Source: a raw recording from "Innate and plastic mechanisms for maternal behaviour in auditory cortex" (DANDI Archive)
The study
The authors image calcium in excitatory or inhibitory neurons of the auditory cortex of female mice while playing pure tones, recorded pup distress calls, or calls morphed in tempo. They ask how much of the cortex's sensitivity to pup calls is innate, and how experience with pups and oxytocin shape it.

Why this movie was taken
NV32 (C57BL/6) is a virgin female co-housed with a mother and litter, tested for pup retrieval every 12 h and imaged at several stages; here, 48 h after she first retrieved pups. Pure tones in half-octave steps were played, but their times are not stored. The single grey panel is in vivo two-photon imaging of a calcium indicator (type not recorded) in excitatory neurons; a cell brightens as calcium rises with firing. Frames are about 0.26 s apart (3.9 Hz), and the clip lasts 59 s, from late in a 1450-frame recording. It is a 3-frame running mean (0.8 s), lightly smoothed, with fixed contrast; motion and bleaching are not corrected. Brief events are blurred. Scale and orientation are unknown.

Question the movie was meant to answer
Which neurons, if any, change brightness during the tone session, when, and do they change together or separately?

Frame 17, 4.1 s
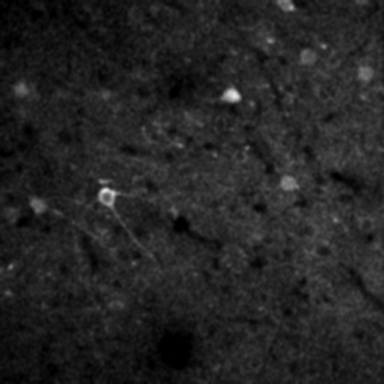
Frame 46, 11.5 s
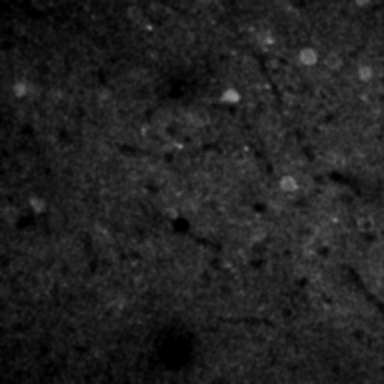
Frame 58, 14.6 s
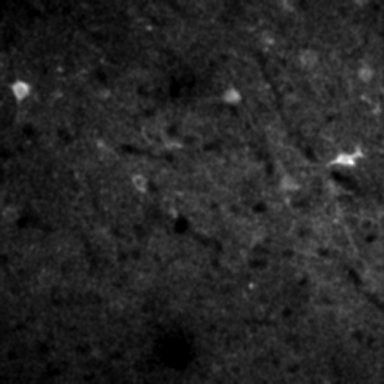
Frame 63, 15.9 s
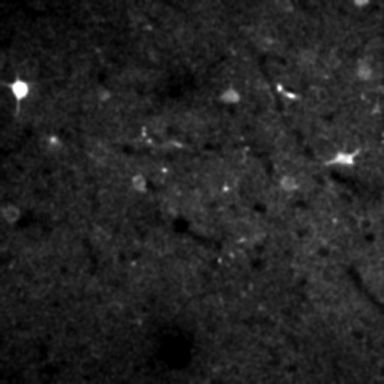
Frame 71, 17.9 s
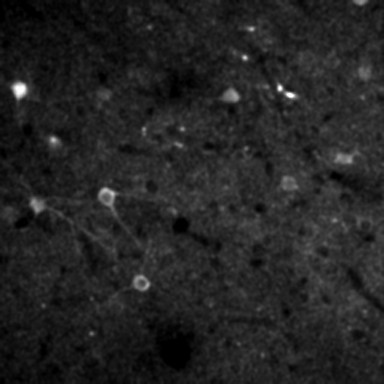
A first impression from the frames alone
New activity may start at roughly 3 s intervals, with different cells taking part each time. Seen in frames and notes: prominent rises fall near 14.6 s (scattered group), 17.7 s (trio), 20.5 s (trio's second peak, lower ring), 26.1 s (ring pair), 29-30 s (local pair), 32.5 s (filled and branched cells), 35.3 s (ring near the top edge), 37.9 s (trio), 47 and 50 s (ring pair of the trio), 53 s (scattered group) and 55.8 s (mid-field filled cell). Most gaps are near 3 s or twice that. Inference: a regular external drive, such as the unrecorded tone schedule, or a slow internal rhythm could pace the network while the responding cells change with tone frequency. If so, stimulus phase could be recovered from the calcium signal alone. The list was chosen after the fact, and rises near 4.1, 22.5 and 57.3 s fit poorly, so chance remains a serious explanation.

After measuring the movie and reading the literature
Scattered activity rises, but no reliable 3-second beat
Cells in this patch of auditory cortex brighten at many of the named times, but only 4 of 21 gaps between automatically detected activity peaks are near 3 seconds, and a faint hint of a 2.9-second beat is not convincing and is missing from a second recording of the same mouse.

Tests that could not be run come first: there is no tone log, the paper's Methods could not be opened, the record gives no tone interval, and 232 of 1450 frames were available. Cause is therefore untested.

What is seen: cell bodies and processes at 71 sites brighten at scattered times, giving 22 above-average activity peaks. Ten of the reader's twelve times match a peak, but twelve of the 22 peaks are absent from the list. Only 4 of 21 gaps are near 3 s.

The strongest spectral period is 2.90 s, but peaks as large arise in 39-47% of shuffles across 1.8-8 s. Tests confined to 2.7-3.3 s are kinder: 0.04-0.11 for most spectra with all sites, and 15 of 22 peaks near a fitted grid (p=0.0007). That last figure shrinks to p 0.12-0.30 when shuffles may also choose their best grid by count, though 0.004-0.024 with a more lenient null. The band was chosen because of this clip, so these are hints. The ten largest events show no such period, and merging sites that may belong to one cell leaves nothing significant in the spectrum.

In a second recording of the same mouse with the same type of tones there is no 2.9 s peak (p=0.49), nor a spectral one in the other four. One of them, NV54, fits a 3.26 s grid at one tolerance of three. Planted beats are recovered when typical-size responses occur in three to five sites per beat, but weaker ones are missed.

Two further claims are narrowed. "Together": clustering beyond independence disappears in this movie once correlated sites are merged (42 sites, p=0.43), so part or all may be one cell's processes counted repeatedly. "Different cells": true, but overlap equals chance.

Processing: a 0.8 s running mean blurs onsets and rounds peaks but has no 2.9 s component; movement is at most 1 px. Excerpting matters more: 59 s holds about 20 cycles, and the clip was one of many, so a chance peak is easy to find. Averaging could merge neighbouring events and hide faster pacing.

My explanation (inference, about 80%) is irregular sparse activity with a selectively remembered list. The nearest paper opened, PMC6737089, already describes irregular, variable, correlated ensembles in mouse auditory cortex with and without tones. Nothing new is left except an unproven peak, which the stimulus log or full recording would settle.

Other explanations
(1) Tones about 2.9 s apart pace a minority of events. For: the band-limited results above. Against: no peak in 866 (p=0.49), in neuropil or in the ten largest events; spectrum not significant after merging sites. Weak or sparse drive would be missed. About 0.15. The needed tests (tone log; protocol interval; all 1450 frames) could not be run.
(2) Slow internal rhythm near 3 s. For: only the same weak peak. Against: no spectral repeat in 5 movies. About 0.03.
(3) Tones at another or jittered rate evoke some events. Related methods use 0.5-1 Hz (PMC8387235) or 4-6 s (PMC6737089); compatible with the best explanation, untestable here.
(4) Movement or arousal. For: motion-onset correlation 0.17, p=0.02 here and 0.40, p<0.001 in 866. Against: shifts at most 1 px here, cell-shaped signals, and clustering unchanged when the fastest 20% of frames are dropped. It may time a few events but does not create them.
(5) Processing. Running mean, see the full report: unlikely to make a 2.9 s beat.

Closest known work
Nearest: PMC6737089 (passages read). Two-photon imaging of mouse A1: highly variable ensembles, irregular correlated firing, with and without tones. Same: irregular, changing small groups. Differs: tone times known (4-6 s), silence recorded. Nothing is left as new here beyond one unproven 2.9 s peak.
PMC12866753 (read): awake layer 2/3 shows desynchronised activity and population bursts; sounds every 2 s.
PMC12685297 (read): repeats of one sound activate differing ensembles, with known trials.
PMC13326863 (read): twitches modulate some auditory-cortex cells; bears on arousal.
PMC7331716 (read): half-octave tones in C57BL/6, 4-6 s.
PMC8387235 (read): related study, 0.5-1 Hz tones to find auditory cortex electrically; a different protocol.
A search on recovering stimulus timing returned mainly entrainment studies; none opened.

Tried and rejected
Event-time scan: highest at 2.9 s here, not in the other five movies (shuffles not run on it). Neuropil spectra: one nominal hit, NV21 at 5.16 s, p=0.046 of 6 movies, not claimed. Joint tone-movie scan: 6.92 s, p=0.35; largest-event settings favour 3.5 s, p 0.06-0.11. Reader's list versus random spaced times: p<0.001, or 0.007 with its misfits, discounted because the times were selected. My first claim that cells cluster beyond independence was withdrawn in part after the merging test. Guessing the tone interval from recording length: dropped. Testing all 1450 frames: not possible.

